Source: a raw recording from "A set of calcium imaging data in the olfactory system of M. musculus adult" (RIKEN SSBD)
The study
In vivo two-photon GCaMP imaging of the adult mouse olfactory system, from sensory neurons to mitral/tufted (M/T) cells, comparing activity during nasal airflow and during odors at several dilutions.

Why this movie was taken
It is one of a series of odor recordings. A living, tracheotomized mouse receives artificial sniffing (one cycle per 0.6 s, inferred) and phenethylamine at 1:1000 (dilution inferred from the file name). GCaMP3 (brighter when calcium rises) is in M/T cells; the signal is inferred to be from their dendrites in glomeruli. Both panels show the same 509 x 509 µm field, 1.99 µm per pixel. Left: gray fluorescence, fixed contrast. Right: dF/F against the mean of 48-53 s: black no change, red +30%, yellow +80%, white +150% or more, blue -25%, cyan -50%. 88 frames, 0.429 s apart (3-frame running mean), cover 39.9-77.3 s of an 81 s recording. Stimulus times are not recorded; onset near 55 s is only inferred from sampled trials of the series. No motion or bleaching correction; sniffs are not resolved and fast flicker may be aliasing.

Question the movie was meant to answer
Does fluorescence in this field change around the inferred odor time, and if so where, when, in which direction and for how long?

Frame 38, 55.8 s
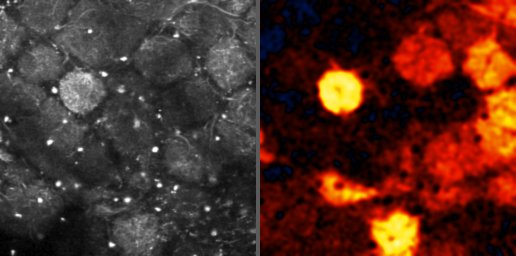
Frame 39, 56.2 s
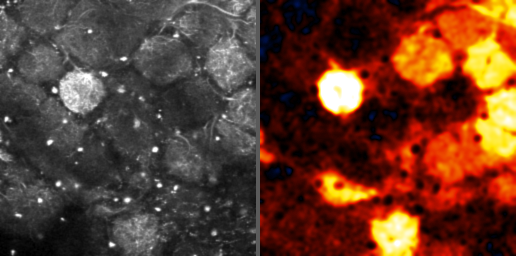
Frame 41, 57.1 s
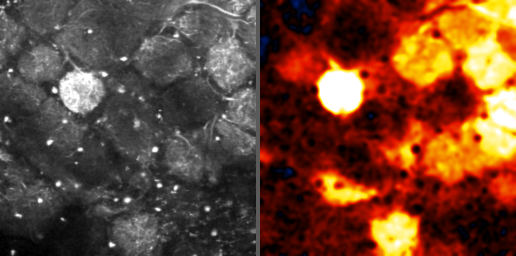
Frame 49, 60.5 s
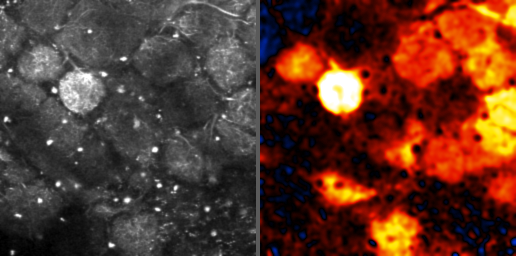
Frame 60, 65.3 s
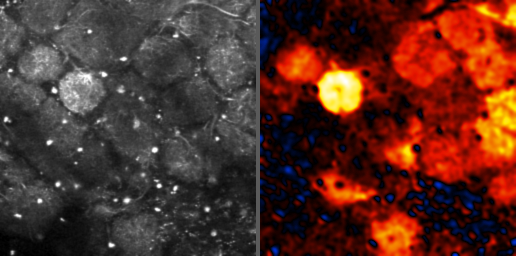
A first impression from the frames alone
A weak, late glomerulus reaches its maximum as its strong neighbours collapse. Seen: these M/T tufts stay near baseline while neighbours peak (55.8-58 s). They climb from about 15% to 26% at 65-67 s, then to about 33% at 68.3 s as adjacent glomeruli lose most of their signal, and they stay raised for several seconds. Light spillover should fall with the neighbours, so it cannot explain the rise. Inference: strong neighbours may inhibit this glomerulus through periglomerular or short-axon cells until they weaken, or its low-sensitivity receptor input may integrate slowly. The climb starts before the collapse, so a pure odor-off response does not fit. Earlier notes report a similar but weaker late rise in two repeats (about 17% and 11%).

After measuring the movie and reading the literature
A quiet smell unit peaks as odor ends
In the mouse smell center, one small input unit stays almost silent while its neighbors respond to an odor and brightens as they switch off, weakly in two repeats and strongly in a third; the cause is untested, and four other small areas also rise at that moment.

What cannot be tested comes first. These files have no stimulus times, no blank, no second odor duration and no sensory-axon or drug data. The cause of the late rise is therefore open, and everything below concerns one glomerulus in three repeats of one field.

The observation is real. In the main movie the glomerulus stays at 10-12% until 64 s, reaches 23% at 66-67.2 s and 34% at 68.2 s, while four neighbours fall from 43% to about zero. The early 10% is brightest at the edge, as stray light would be; the late signal is not. Surrounding light falls as the target rises, so spillover cannot make the peak. Drift is at most 0.35 pixel.

The other repeats narrow the claim. A late maximum occurs in 3 of 3 movies (12, 17 and 34%). The whole-mask step at collapse exceeds baseline fluctuation in 2 of 3 raw, and in 3 of 3 after spillover correction at three scales. In the upper-right part it does so raw in 3 of 3 (7.8, 9.7 and 16.7 points), narrowly in movie 1. That part was picked after seeing the map. A strong climb before the collapse occurs in 1 of 3; movie 2 has a small one and movie 1 none beyond noise.

Neighbour activity before the collapse was the same in all three movies (43-45%), so waning of the imaged neighbours alone does not explain the strong climb. In movie 3 the climb is about equal in both parts (12.1 and 12.8 points), whereas the step is 16.7 and 4.0. I therefore favour two parts, a slow variable input and an offset response, at about 50%. Movie 2's small climb leaves room for one process of varying size.

The step is not special to this glomerulus. Four other regions step by more than 4 points in 3 of 3 movies, including an upper-left glomerulus by 10-11 points. This makes a shared offset effect likely: a neural offset response, the end of sensory-neuron inhibition, or a delivery transient. Release from lateral inhibition remains possible, about 30% for the step, but is not shown.

The running mean blurs order over about 1.3 s and cannot make a climb of several seconds.

The nearest result that I opened is PMC8059884: slowly increasing glutamate input in weakly responsive glomeruli beside adapting strong ones. Slow and off responses to long odors are known in mitral cells (PMC4219419), and duration-tracking offset responses in juxtaglomerular cells (PMC3578271). What is left as new is their meeting in one glomerular tuft. The source paper could not be read.

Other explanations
1. Spillover. Falls as the target rises, so it cannot make the late peak; it probably makes most of the early 10%. Under 3% for the peak. It does reduce the raw step and hence its visibility in movie 1.

2. Motion or display. Drift small and alike. Under 3%.

3. Release from lateral inhibition as sole cause. Fits the step; matched neighbour levels speak against it for the climb, unless inhibition comes from outside the field or its gain varies. 15%.

4. Slow sensory input alone, peaking near offset by chance. Fits the climb; does not predict steps at the same moment in 3 of 3 or in other regions. 12%.

5. Sensory-neuron inhibition or antagonism ending with the odor. Fits the step as well as lateral inhibition; not separable here. 25% for the step.

6. Airflow or valve transient, or a brief contaminant pulse, at odor end. Supported by five regions (target included) that step by more than 4 points in 3 of 3 movies. Does not explain the climb. No blank movie. 25% for the step.

7. One offset-plus-climb process of variable size. Movie 2's small climb fits; the different maps (r = 0.38) and the part-wise dissociation in movie 3 do not, though noise and spillover blur both. 25%.

Numbers for the step and for the whole are separate questions and overlap.

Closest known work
NEAREST OPENED: PMC8059884: glutamate on M/T dendrites shows slow facilitating rises; in awake mice higher concentration recruits slowly increasing responses in weakly responsive glomeruli while strong ones adapt. Same: a weak slow glomerulus beside strong adapting ones. Left as new: a maximum tied to odor end, in M/T tufts; the passages read do not describe one.

PMC4219419 (opened): with 15 s odors mitral cells show slow rises and occasional off-responses; none in almost 1000 external tufted cell-odor pairs. Differs: single cells.

PMC3578271 (opened): juxtaglomerular OFF responses whose latency follows odor duration. Differs: interneurons, with the duration test missing here.

PMC8578712 (opened): after blocking excitation, M/T suppression is replaced by a slow tonic increase. Differs: pharmacology, no offset peak in the passages read.

PMC3610170 (opened): apparent offset responses in awake mice from sniff bursts. Differs: artificial sniffing here (inferred).

PMC11908152 (opened): inter-glomerular normalisation; model without time course.

PMC4672005 (opened): passages on adaptation of single cells; no offset response found in them.

PMC7335155 (search result only, not opened): antagonism in sensory neurons.

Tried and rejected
Rejected for the late peak: spillover, drift, saturation, repeated frames, baseline brightness. Rejected for the climb: weaker imaged neighbours in movie 3.

Went against my reading: movie 1 raw whole-mask step is inside its baseline range; lower-left raw step is within or near baseline range in 3 of 3; movie 2 has a small climb, so my earlier 'only in movie 3' is narrowed to 'strong only in movie 3'; four other regions also step in 3 of 3, near (x, y) 40,13; 13,93; 111,113; 18,172; cross-movie step-map correlation (0.77-0.85) is partly shared spillover loss and is not used as proof; movie 1's target fails the raw late-maximum map threshold.

Could the data handling produce it? The 3-frame running mean spreads a sudden change over about 1.3 s, so order within a frame or two of offset is unresolved; it cannot make a climb of several seconds. dF/F without offset subtraction and blurring change size and spread, not direction; the gray panel agrees. The excerpt ends at 77.3 s, after the peak. The supplied movie is a time excerpt; one optical plane is shown, and focus shifts were tested only indirectly.

